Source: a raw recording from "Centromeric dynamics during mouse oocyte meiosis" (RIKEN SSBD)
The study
The collection holds confocal time-lapses of mouse oocytes in meiosis, on SUMO, PIAS ligases, Sgo2 and PP2A at centromeres, and on centromeric cohesion.

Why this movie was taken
It is one of several recordings of oocytes expressing mEGFP-Rec8f-mCherry-CENP-C, a fusion placed at kinetochores whose two fluorescent tags are joined by what is, by its name, a cleavable Rec8 fragment. A companion set uses a non-cleavable version, Rec8f(nc). Left: fluorescence, a maximum projection of 5 planes 3.9 µm apart; green is mEGFP and magenta mCherry, probably both on the fusion (the archive's colour key seems copied from another set). Right: transmitted light, middle plane only. The field is 35 µm, 0.138 µm per pixel. There are 165 frames, about 2.03 min apart, from 0 to 332.7 min; the stage at the first frame is not recorded. Jumps of the whole field are probably microscope re-centring. Images are smoothed, gamma 0.8, with fixed contrast per channel; bleaching is uncorrected, and a weak channel can show mostly background.
Question the movie was meant to answer (inferred from the construct): how do the green and magenta signals at kinetochores compare over time during meiosis, and does their relation change?

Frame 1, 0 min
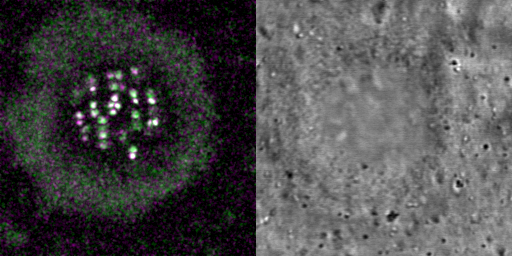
This is a mouse oocyte in meiosis, carrying a sensor for separase at its kinetochores. Rec8-containing cohesin holds sister chromatids together. At anaphase I, APC/C destroys securin and cyclin B1, and the freed separase cuts Rec8 along the chromosome arms so that homologues part. Sgo2 and PP2A keep Rec8 dephosphorylated near centromeres, protecting it until meiosis II. CENP-C anchors the fusion in the inner kinetochore, so cleavage of the Rec8 fragment should release mEGFP while mCherry-CENP-C stays. A lasting fall in mEGFP relative to mCherry would report cutting, whereas loss of both would suggest bleaching, defocus or turnover.

For now the fusion looks largely intact, since most kinetochores carry both tags. Some lean toward one tag, perhaps from noise or slight offset between channels. The chromosomes have no nuclear envelope or nucleolus visible around them, so germinal vesicle breakdown has probably happened. Roughly thirty kinetochore spots, many in close pairs, are scattered over about 11 µm with no clear single plate, which suggests prometaphase or a spindle viewed obliquely. The smooth, granule-poor centre in transmitted light is probably the spindle region. The faint shell around it, present in both channels, may be organelle-rich cytoplasm with autofluorescence or unbound fusion. Whether the pairs are sisters or homologues, and hence the meiotic division, remains unsettled.

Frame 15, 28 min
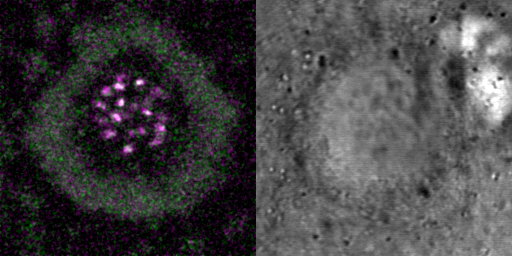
The oocyte has most likely entered anaphase, with separase now cutting the kinetochore sensor. Until 14 min the kinetochores stay in close pairs and carry the two tags about equally. At 16 min mEGFP starts to slip, by 18 min it is near two thirds of mCherry, and by 28 min near half. Bleaching alone is unlikely, because the switch is abrupt and the surrounding shell keeps its tag balance. Defocus should dim both tags, so cleavage of the Rec8 fragment, releasing mEGFP from CENP-C, fits best.

The chromosomes part during the same few minutes. The array, about 12 µm long at 14 min, stretches to 14 µm at 16 min and about 18 µm at 18 min as its pairs break up; at 20 min a main group lies 5 to 9 µm from a few kinetochores beyond a gap, and at 22 min only the main group is in view. Almost all kinetochores vanish at 24 min, then about twenty return as a tighter cluster. They probably moved partly along the viewing axis and between the widely spaced planes, so the cluster may be one segregated set with its partner out of view. The starting array now looks more like metaphase seen nearly end-on. Whether this is anaphase I or II remains unproven.

A bright, two-lobed body comes into view beside the spindle by 26 min in transmitted light. A bright patch lay there before the chromosomes moved, so this division need not have made it.

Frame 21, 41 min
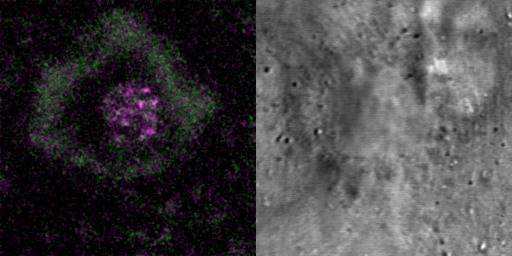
The segregated chromosomes appear to be moving into late anaphase or early telophase, with their kinetochores drawing together. The visible set tightens steadily from about 10 µm to 8 µm across, and its separate spots become a crowded patch. Shortening kinetochore fibres and convergence toward a spindle pole would explain this. A partner set is still not visible, as expected if the spindle lies roughly along the viewing axis.

The kinetochores remain mCherry-rich, with no recovery of mEGFP, and the whitish remnants at 28 to 30 min have mostly gone. mCherry also dims, so focus or bleaching may contribute, but the lasting imbalance strengthens the case for cleavage.

The surrounding shell shrinks and becomes angular, probably as organelle-rich cytoplasm closes around a narrowing spindle, or because the imaged planes now cut it elsewhere. In transmitted light, dark bands divide the once round, smooth zone. This could be cortical deformation before polar body extrusion, but no furrow can be identified, and the meiotic division remains unsettled.

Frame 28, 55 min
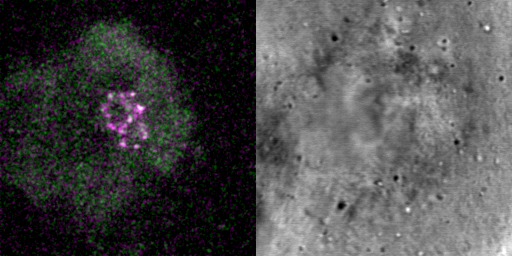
The segregated chromosomes have probably reached telophase, and their kinetochores remain gathered as a compact set. The cluster narrows from about 8 to 6 µm across, although its length changes little. By 55 min its roughly twenty spots outline open rings, as expected if chromosomes surround a spindle pole or midzone seen end-on.

The kinetochores still carry about half as much mEGFP as mCherry, so the cut sensor has not yet been replaced to a measurable degree. Both tags brighten together between 41 and 55 min, along with the surrounding shell, and several spots therefore look whiter without any shift in tag balance. The earlier mCherry dimming was thus probably largely a matter of depth or focus.

The signal-poor zone fills with diffuse signal from the shell, most obviously after 45 min, leaving the kinetochores off-centre. The spindle may be shrinking and letting cytoplasm in, or the planes may now cut through cytoplasm beyond it. No furrow, polar body or partner set is identifiable.

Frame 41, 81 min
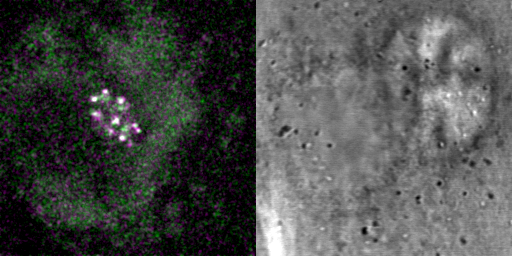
Uncut sensor is probably reloading onto the kinetochores now that separase is inhibited again, resetting the sensor for the next division. The mEGFP return begins at about 57 min: its level relative to mCherry climbs from about 0.5 at 55 min to 0.7 at 63 min, 0.8 at 69 min and 1.0 by 79 to 81 min, close to the balance before anaphase. mEGFP itself nearly doubles while mCherry stays about level, so mCherry bleaching does not explain the change. New synthesis and exchange of cleaved for intact fusion are both possible; the steady mCherry would fit exchange, unless bleaching hides added molecules.

The kinetochore set stays compact and distinct, with no pronucleus visible, while a signal-poor zone reopens beside it and the surrounding shell becomes ring-like again from about 69 min. A meiosis II spindle may be starting to exclude organelles, so the earlier infilling was probably temporary or a change of plane. This favours a first anaphase, without proving it.

In transmitted light, the two-lobed granular body first seen around the time of anaphase comes back into focus beside the chromosomes, now with a dark border. It contains no partner kinetochores. The first polar body is one possibility, but a bright patch already lay there before segregation, so an inclusion in or over the oocyte fits at least as well.

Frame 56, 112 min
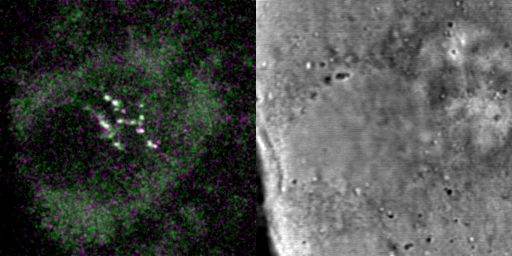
The oocyte is probably building its meiosis II spindle, with the chromosomes entering prometaphase II. The compact kinetochore set loosens from about 91 min, and by 105 to 112 min it has spread from roughly 6 to 9 µm in width into uneven rows and short pairs. Some pairs may be sister kinetochores being pulled toward opposite poles, but projection could also place unrelated ones together, and no plate is visible.

The signal-poor zone sharpens into a clear area ringed by the shell, matching an expanding smooth, granule-poor region in transmitted light. A growing spindle that excludes organelles would explain both. The kinetochores lie toward the side facing the granular body.

Most kinetochores now carry mEGFP at least as strongly as mCherry, so the sensor appears reloaded and separase inactive, although mCherry bleaching could exaggerate the shift. Renewed spreading without a visible pronucleus strengthens the case that the earlier division was anaphase I. The granular body still shows no kinetochores, and its identity stays open.

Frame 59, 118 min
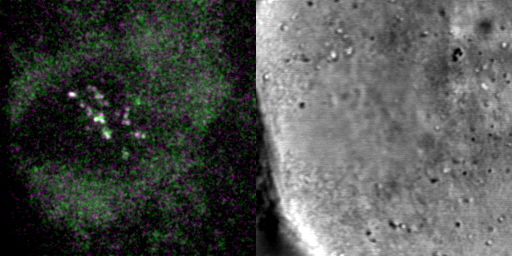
The chromosomes are probably still congressing in prometaphase II, with no sign of a new anaphase. Their kinetochores stay spread over about 10 µm. The row at 112 min gives way to a dimmer, scattered pattern at 114 min, then to one dense oblique row with smaller groups beside it at 116 to 118 min. Microtubule-driven movement could explain this, but focus evidently changed too: the granular body loses most of its outline in transmitted light. The row may be a forming plate, though the kinetochores outside it argue against full alignment.

The kinetochores now lie further inside the signal-poor, granule-poor zone, consistent with chromosomes settling into the spindle, or with a different depth. Faint curved outlines appear there in transmitted light, overlapping some of the kinetochores, and are probably the chromosomes themselves.

Most kinetochores keep both tags. A few favour mCherry, but there is no collective loss of mEGFP, so separase probably remains inhibited.

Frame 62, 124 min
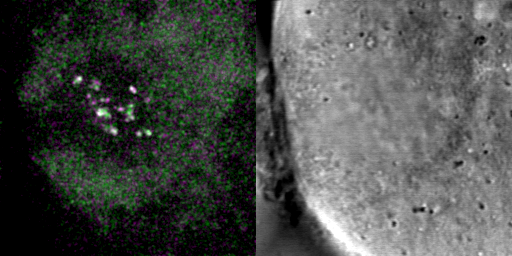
The chromosomes still appear to be in prometaphase II, and the dense oblique row at 118 min has not become a plate. By 120 min its kinetochores have loosened into scattered single spots and short pairs, and a similar layout is present at 124 min, still about 11 to 12 µm at its longest. Chromosomes may be shuffling on dynamic microtubule attachments, so the row was more likely a passing alignment or a projection effect than a forming plate.

At 122 min many kinetochores dim or vanish in both tags, then return two minutes later in nearly their former places. Granules in transmitted light change at the same time, so this was a shift of focal plane, not cleavage. Both tags persist at most kinetochores, consistent with separase staying inhibited.

The signal-poor, granule-poor zone remains around the chromosomes and reaches toward the nearby oocyte edge, where the shell is thin. This fits a spindle lying close beneath the cortex, as is usual in meiosis II.

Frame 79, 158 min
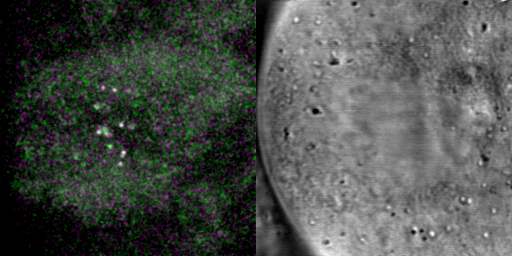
The oocyte is probably still organising its meiosis II spindle, with chromosomes redistributing rather than separating. From 124 to 136 min the kinetochores change from scattered groups to an open, ring-like array around the signal-poor zone, and by 142 min they span nearly 15 µm. Chromosomes spread around the surface of a forming spindle would give this pattern; a prometaphase belt of this kind is known from meiosis I, but here a tilting spindle is equally possible.

One close kinetochore pair sits at the far end of the spread array from about 146 min and is left some 8 to 10 µm from the main group at 154 to 156 min, as the rest draw together. It is probably a chromosome that has not congressed.

By 152 to 158 min only about a dozen dim kinetochores remain visible, in a narrower group. This is not good evidence for congression: both tags have weakened, and the oocyte outline and granules have changed, so some kinetochores probably left the imaged depth. Those remaining show no collective loss of mEGFP, consistent with separase staying inhibited.

The smooth spindle region persists in transmitted light, but shell signal now separates the kinetochores from the oocyte edge, by at least 10 µm. This weakens my earlier claim that the spindle lies against that stretch of cortex.

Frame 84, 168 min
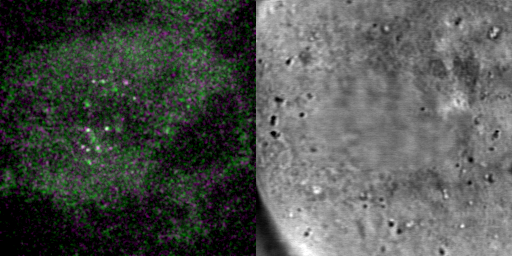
The chromosomes probably remain in prometaphase II, still redistributing without dividing. At 160 and 164 min more kinetochores are in view than at 158 min, so many of those missing had only left the imaged depth. By 166 to 168 min they form two uneven groups with a sparse gap between them. This does not look like anaphase II: the whole array stays about 10 to 11 µm long, both tags persist at most of the brighter kinetochores, and the gap was not preceded by a plate. Opposite sides of a chromosome belt around the spindle would explain it, as would chromosomes lost between planes.

A lone spot carrying both tags lies about 12 to 14 µm from the main set, seen from 160 to 166 min and faint or lost by 168 min. It appears on the same side as the kinetochore pair left 8 to 10 µm out at 154 to 156 min, so it is probably that same unaligned chromosome, now farther away and near a spindle pole. It drops from view at 158 min, so the link is not certain, and a fusion aggregate is not excluded.

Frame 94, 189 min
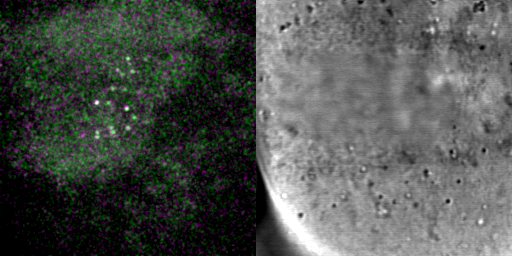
The chromosomes are probably congressing toward the equator of the meiosis II spindle, though not yet into a stable plate. By 172 min kinetochores occupy the gap seen at 168 min, so that gap was not the start of anaphase II. The array stays about 10 to 11 µm long but tends to narrow, from roughly 7 µm across at 172 min to mostly two rows about 2 to 3 µm apart at 185 min. These rows could be sister kinetochores facing opposite poles across a plate seen edge-on. By 189 min they have loosened to about 5 µm, so alignment is incomplete or the spindle is tilting.

The band now crosses the middle of the smooth zone, whose long axis, some 20 µm or more, runs roughly perpendicular to it. This is the clearest bipolar-spindle geometry so far, although the microtubules are unlabelled.

Most clear kinetochores keep both tags, consistent with separase remaining inhibited. The lone distant spot is no longer identifiable, so its nature stays open.

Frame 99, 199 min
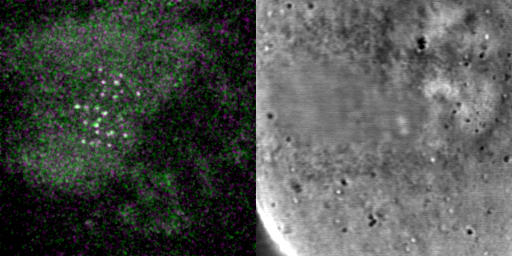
The chromosomes probably remain around the equator of the meiosis II spindle, still jostling rather than locking into a plate. The two-row arrangement partly returns at 191 min, but by 193 to 199 min the kinetochores form a looser band, still about 10 µm long and reaching roughly 8 µm at its widest. Unsettled microtubule attachments would explain this, though a tilting spindle or alternating focal depth could too, since granules and the oocyte edge also change between frames. The earlier narrowing was therefore not lasting congression.

More kinetochores are clear by 199 min, about twenty. Individual ones lean toward either tag, but there is no collective loss of mEGFP, consistent with separase remaining inhibited.

The granular body regains its rounded outline, just beyond one end of the smooth spindle zone. It still contains no identifiable kinetochores, and it lies well inside the oocyte's outline in this view, so its position is not good evidence for a first polar body.

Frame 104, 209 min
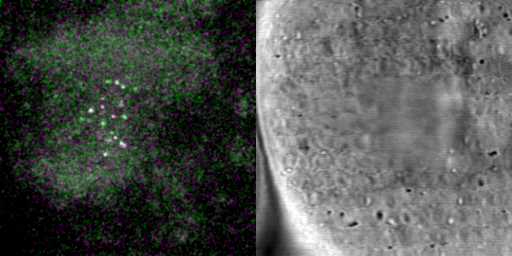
The chromosomes probably remain around the meiosis II spindle equator, with no sign of anaphase II. Their kinetochores stay in a loose band about 9 to 10 µm long, narrowing from roughly 8 µm across to mostly 5 or 6 µm from 203 min. No clean double row forms, and the spots rearrange between frames, so this is not convincing alignment; tilt or lost planes could narrow the band equally well. Fewer are visible at 207 min, but several return at 209 min.

At 203 to 205 min a few kinetochores favour mCherry, one strongly, but others keep clear mEGFP and the imbalance does not spread, consistent with separase remaining inhibited.

Granular cytoplasm replaces the end of the smooth zone away from the granular body by 209 min, leaving the kinetochores near its margin. The spindle could be tilting or shifting, but the oocyte edge and granules change too, so a different transmitted-light plane is more likely than spindle shortening.

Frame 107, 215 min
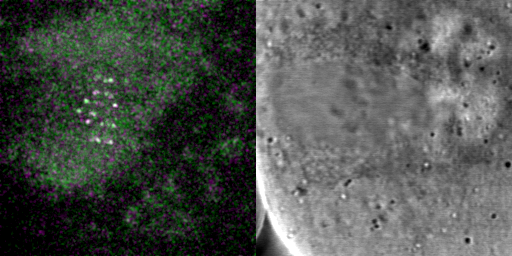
The chromosomes probably remain aligned loosely around the meiosis II spindle equator, with sister kinetochores not yet separating. The kinetochores split briefly into upper and lower groups at 211 min, but others lie between them by 213 min. At 215 min about 15 to 20 form a band roughly 9 µm long and 5 µm wide. Several sit in short pairs lying roughly along the presumed spindle axis, as expected for bioriented sisters, although projection could pair unrelated ones.

The full smooth zone is back from 211 min, about 20 µm long, with the kinetochores near its middle and the granular body at one end. The spindle therefore had not shortened at 209 min; the transmitted-light plane had shifted. Small dark patches within the zone, close to some kinetochores, may be chromosomes.

A few kinetochores favour mCherry at 211 to 213 min, but most keep both tags at 215 min, consistent with separase staying inhibited. A metaphase II-like arrest is possible, but the loose band could equally be late prometaphase.

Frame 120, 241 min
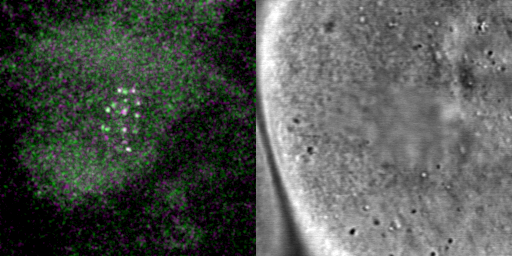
The oocyte now looks increasingly like it is holding at metaphase II, with chromosomes kept near the spindle equator and sisters still together. The kinetochores remain a single loose band about 8 µm long. It widens obliquely to roughly 7 to 8 µm at 233 min, then returns to about 5 µm by 237 to 241 min, so the tilt was temporary. At 237 min many kinetochores form short pairs along the presumed spindle axis, supporting bioriented sisters, and no two sets move apart.

Several kinetochores favour mCherry at 223 min, but mEGFP is clear on most again by 227 min and remains so at 241 min, unlike the collective loss at anaphase I. Separase therefore probably stays inhibited. In unfertilised mouse oocytes, Emi2 restrains APC/C and preserves securin and cyclin B1; that would explain this stability, though slow prometaphase remains possible.

Granular cytoplasm covers the outer end of the smooth zone at 233 and 241 min but not at 237 min, so focus, not spindle shortening, is responsible.

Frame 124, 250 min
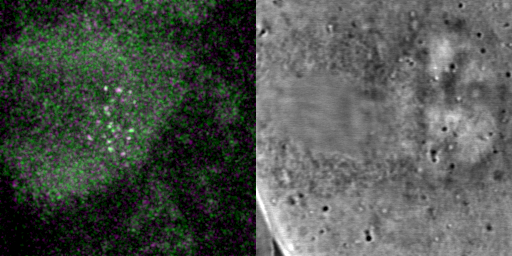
The oocyte probably continues to hold at metaphase II, with sister chromatids still together. From 241 to 250 min the kinetochores stay in one loose band about 8 to 9 µm long and mostly 5 to 6 µm wide, rearranging within it without separating into two sets. Small chromosome movements around the equator would explain this, though changing depth also contributes.

Several kinetochores favour mCherry at 243 min, but many show clear mEGFP again from 245 min. They look dimmer at 250 min, yet mEGFP persists, so this is not the selective loss expected from separase cutting.

The smooth spindle zone is visible almost end to end at 243 to 247 min. At 241 min granular cytoplasm hides its end away from the granular body; by 250 min that end is clear and the opposite one is hidden. A spindle tilted through the imaged depth, cut at different levels as focus drifts, probably explains this better than chromosomes migrating from one pole to the other.

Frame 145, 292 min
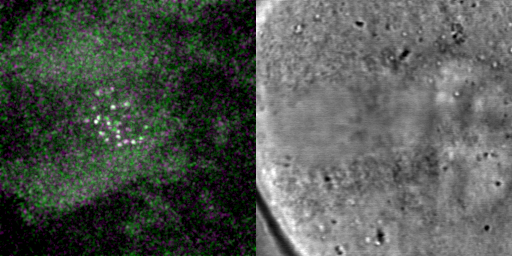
The oocyte probably still holds at metaphase II, with the plate turning or loosening relative to our view rather than dividing. The kinetochores form a band about 8 µm long and 5 to 6 µm wide at 256 to 264 min, then spread obliquely to roughly 8 by 7 µm from 278 min, with an open centre at 284 min. By 292 min spots occupy that centre again, so the gap was not the start of sister separation. A tilting spindle would show more of the plate's face; chromosomes drifting from alignment is possible too.

Several kinetochores lean toward mCherry at 272 min, when few are clear, but mEGFP is strong on many at 278 to 284 min and both tags coincide on most by 292 min. Separase therefore probably remains inhibited.

The smooth spindle zone, hidden at its outer end at 256 min, is again about 20 µm long, with the kinetochores near its middle and faint dark patches among them that may be chromosomes.

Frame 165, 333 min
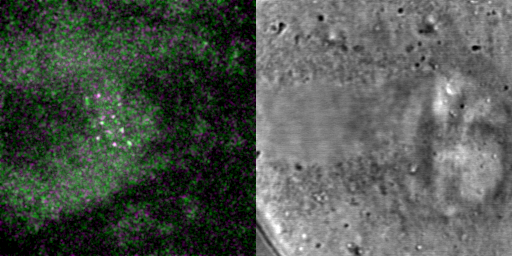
The oocyte ends the recording probably still held at metaphase II, with sister chromatids together. The kinetochores spread over about 8 by 8 µm from 298 to 312 min and leave a brief central gap at 306 min, then gather into a compact band about 6 to 7 µm long and 4 to 5 µm wide by 327 min. A dark stripe crosses the smooth spindle zone at the same level, probably the chromosome plate seen edge-on. The earlier spreading is therefore better explained by tilt or jostling than by anaphase. By 333 min only about ten dim spots remain, probably because others left the imaged depth.

Individual kinetochores lean toward either tag, but mEGFP is strong on several at 312 min and, on average, still about matches mCherry at the end. Across the movie, the sensor thus shows one abrupt, collective mEGFP loss, at the presumed anaphase I, followed by recovery. Emi2-restrained APC/C could keep separase inhibited here, though neither is measured. The granular body sharpens again beside one spindle end; with no kinetochores in it, and a bright patch at its place before anaphase, it cannot be called a polar body.

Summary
In oocytes, separase cuts Rec8 cohesin to let chromosomes part, and this sensor reports that cut at kinetochores: cleavage should release mEGFP while mCherry-CENP-C stays. At 0 min the oocyte carries about thirty visible kinetochores, many paired and with both tags, probably near metaphase I seen end-on. Between 14 and 20 min the pairs break up, the array stretches from about 12 to 18 µm and splits, and mEGFP falls collectively, as expected if separase becomes active at anaphase I. About twenty kinetochores then gather into a compact set by 41 to 55 min; only a few of the partner set are ever glimpsed. From about 57 to 85 min mEGFP returns, probably as uncut fusion loads once separase is inhibited. The set spreads from about 91 min without a visible pronucleus, then shuffles and forms a loose band across a smooth, spindle-like zone by about 189 to 215 min. No second separation follows by 333 min, so the oocyte probably holds at metaphase II. Calling the divisions I and II remains an inference, and no polar body is identified: the granular body beside the spindle holds no kinetochores and has a bright patch at its place before anaphase.

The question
The relation between the tags does change, and this movie largely answers the question. On the brightest kinetochores, mEGFP about equals mCherry from 0 to 14 min, slips at 16 min, drops to about 0.65 of it at 18 min, and stays near 0.5 to 0.65 from 28 to 55 min. It then climbs to about 1.0 by 79 to 85 min, because mEGFP nearly doubles while mCherry stays about level, and no collective loss follows. The shell keeps its balance during the drop, so bleaching does not explain it. Two other cleavable-sensor oocytes also lose mEGFP at segregation and regain it, one less sharply; in one non-cleavable oocyte seen dividing, the balance stays near 0.8 to 1.1. That supports cutting, though one control division, changing depth and uncorrected bleaching limit the strength of the case.

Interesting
1. Kinetochores regain mEGFP within about an hour of losing it. New fusion may be loading, or intact fusion replacing cut molecules; the steady mCherry leans toward exchange, while brightening cytoplasmic mEGFP fits continuing synthesis. I am confident of the return, but not of its cause. Photobleaching or photoconverting one kinetochore set, with and without cycloheximide, would separate exchange from synthesis.

2. The sensor seems to be cut at presumed anaphase I, although native centromeric Rec8 is normally protected then. Sgo2-PP2A protection may not reach the fragment on CENP-C, or the fragment may escape it. Confidence is moderate. Tethering PP2A beside the sensor, or mutating its phosphorylation sites, while imaging native Rec8 would test this.

3. During presumed prometaphase II, a kinetochore pair strays from the array, about 8 to 10 µm out at 154 to 156 min, and a lone spot lies about 13 µm out at 160 to 166 min. They are probably the same chromosome, unaligned near a spindle pole, but it is lost from view and its return was not seen. Confidence is low to moderate. Labelled DNA and microtubules in finer optical sections would show whether it rejoins the plate.

